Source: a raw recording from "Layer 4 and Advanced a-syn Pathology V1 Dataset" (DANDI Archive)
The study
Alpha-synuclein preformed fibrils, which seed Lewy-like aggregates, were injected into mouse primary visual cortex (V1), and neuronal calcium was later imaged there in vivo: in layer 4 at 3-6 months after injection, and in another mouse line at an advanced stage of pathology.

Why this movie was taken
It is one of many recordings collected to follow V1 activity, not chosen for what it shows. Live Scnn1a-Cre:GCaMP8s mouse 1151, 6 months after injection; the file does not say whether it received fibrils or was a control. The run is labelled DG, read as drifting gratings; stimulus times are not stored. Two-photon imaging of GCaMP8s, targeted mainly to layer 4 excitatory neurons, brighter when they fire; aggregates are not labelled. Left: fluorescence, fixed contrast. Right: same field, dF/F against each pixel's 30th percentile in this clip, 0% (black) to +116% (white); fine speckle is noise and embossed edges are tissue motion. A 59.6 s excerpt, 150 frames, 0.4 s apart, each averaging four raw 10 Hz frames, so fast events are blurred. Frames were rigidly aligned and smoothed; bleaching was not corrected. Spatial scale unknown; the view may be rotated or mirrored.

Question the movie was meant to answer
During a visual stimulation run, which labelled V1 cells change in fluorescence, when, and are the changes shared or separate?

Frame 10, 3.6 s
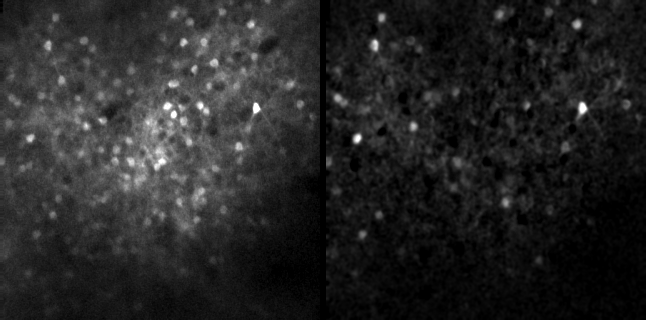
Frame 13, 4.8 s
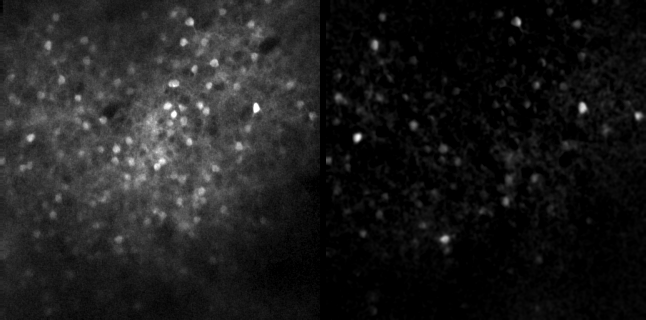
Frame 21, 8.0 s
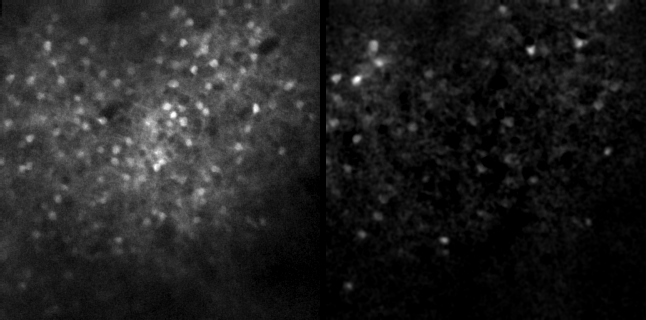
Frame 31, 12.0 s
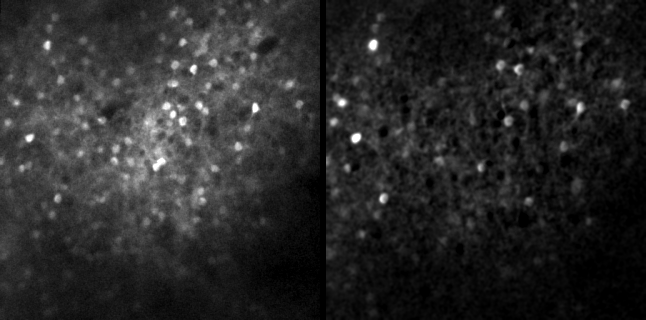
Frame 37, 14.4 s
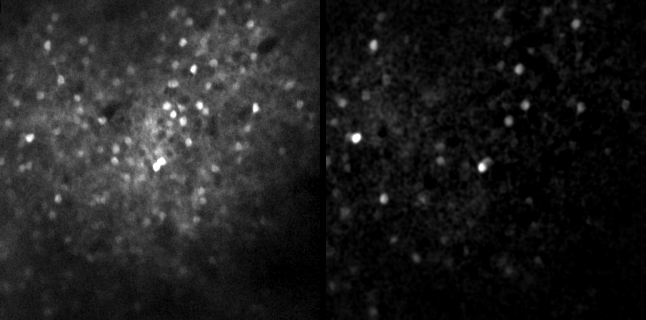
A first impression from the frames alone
Dark discs in the first third mark neurons that become active later. Frames: recurring dark round spots in the raised dF/F background (for example at 3.2-3.6, 12.0, 13.6, 16.0, 19.2 and 22.0 s) appear to sit where somata later light up. These are the cell by the smaller vessel that flares at 45.2 s, the one above it that is intense at 52.4 s, the second marginal neuron (40-58 s), the touching-pair member bright at 25-32 s, and central cells active after 34 s and at 52-57 s. The notes treated such spots as silent cells or motion. Inference: because each pixel is referenced to its own 30th percentile, these cells probably stayed raised for much of the later clip. Their early level then looks low against neighbours whose baseline was set in the dimmer last third. The discs would therefore report a lasting rise in late-active cells rather than early inhibition. Part of the effect is a normalisation consequence; a slow focal shift is an alternative.

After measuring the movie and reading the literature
Early dark spots come from the movie's baseline
Many dark spots seen early in the brightness-change movie sit on nerve cells that brighten later, but they appear because each pixel is compared with its own level over the whole minute while its surroundings fade, so they are not evidence that those cells were silenced.

Two tests come first. A structural channel, needed to separate calcium from focus change, does not exist here, and raw frames were not available. The prediction that all discs mark late-active cells came out against the claim: 17 of 26 disc cells gained more than 10% later, 9 did not, and 12 of 29 late gainers had no disc.

The movie shows layer 4-targeted V1 neurons during a visual run. In the first 22 s, the dF/F panel holds dark spots in a raised background. Of 82 blobs found blind, 26 lay on 261 clear somata. Those cells gained a median 22% later, other somata lost 4%, and brightness-matched cells did not approach this. Among deep discs, 14 of 16 were late gainers. Most named cells check out; the touching-pair member does not. The 13 disc cells free of display saturation gained only 9% in median.

The discs are produced by processing acting on real fluorescence changes. Each pixel is referred to its own level over the excerpt, and neuropil loses 9% during it. Most pixels take zero late and look raised early; a late-brightening cell takes zero early. Its level is only 3% below its own baseline, while its surround is 12.8% up. Erasing late activity removes all 16 strong discs among the 26 cells; pasting it into 26 quiet cells creates 16. Early-only and rolling baselines leave none of 26. Removing the shared decline cuts strong discs from 21 to 2, though 14 of 26 keep a shallow one. The effect survives 5th and 10th percentiles, so the excerpt-wide reference matters, not the exact percentile. Clipping at zero hides the small true dip. A different excerpt would give different discs (inference); four-frame averaging only blurs time.

Much of the link is arithmetic: time-rotated traces give AUC 0.84 against the real 0.95, and early frames alone predict late gain weakly. The first reader was right about normalisation and about many cells, but 'lasting rise' is too broad. Early inhibition lacks support. Focus drift may contribute. The cause of the neuropil decline is untested.

Weak associations appear in two of five other movies; two are unconvincing and one untestable. Pasted activity makes discs readily only in movies whose surround is raised early.

The record contains no results and no paper was found. The nearest known paper opened discusses genuine negative calcium signals. What remains is a caution: do not read dark spots in whole-clip dF/F as suppression. Nothing here bears on fibrils.

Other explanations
Early inhibition, about 3%. For: raw level is low and clipped at zero early. Against: it is flat and only 3% below clip baseline; 0 of 26 discs survive an early-only baseline. Inhibition lasting throughout the first 22 s cannot be told from a resting level.

Slow focal shift as sole cause, about 5%; as partial contributor, about 30%. The deciding test, a structural channel or z-stack, cannot be run. For: fine structure away from active cells drifts (block correlation about 0.98 between neighbours, about 0.96 first to last); centroid shifts up to 0.76 px; (203,41) has patch correlation 0.69; the last frames move. Against: residual lateral shift at most 0.35 px; 16 of 17 risers keep patch correlation 0.88-0.99; steps occur at different times with decay and repeated peaks.

Permanently silent or unlabelled cells, about 1% for the 17 gainers (they are labelled and brighten); open for some of the 9 non-gainers.

Chance overlap, under 1% for the group: brightness-matched null.

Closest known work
Nearest: PMC7815594 (passages read), 'Calcium Imaging and the Curse of Negativity'. Same: calcium signals below baseline and the danger of assuming non-negativity. Differs: it concerns genuine inhibition, in zebrafish and simulated data. What is left as new is only a worked display example.
PMC5823956 (passages read), FISSA. Same: background can exceed the somatic signal and subtraction can give negative artefacts. Differs: no whole-clip disc effect.
PMC8643497 (passages read): cortical calcium imaging after striatal synuclein seeding. It removes slow fluctuations with a sliding 8th percentile; here a rolling baseline also removes the discs.
PMC7318612 (passages read): z-motion correction in mouse V1; bears on the focus rival only.
No paper on these discs specifically was found. That sustained activity biases a whole-trace percentile baseline is established knowledge.

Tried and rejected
Early-only features as predictors of late gain: brightness rho -0.03, soma/neuropil ratio -0.13, slope 0.18, variability -0.18; weak at best.
A rolling baseline judged by blob counts: 59 blobs left, misleading because blobs are not restricted to somata; measured on the 26 cells, none remained.
Blob counts with p5 or late-only baselines rose to 124 and 105, for the same reason not used as evidence.
Synchronous onset near 23 s: 23 somata stepped up and 14 down then, but 30 stepped up near 10 s, and the onset search began at 20 s.
Following the cells into rec_16238909: different field, map correlation -0.08.

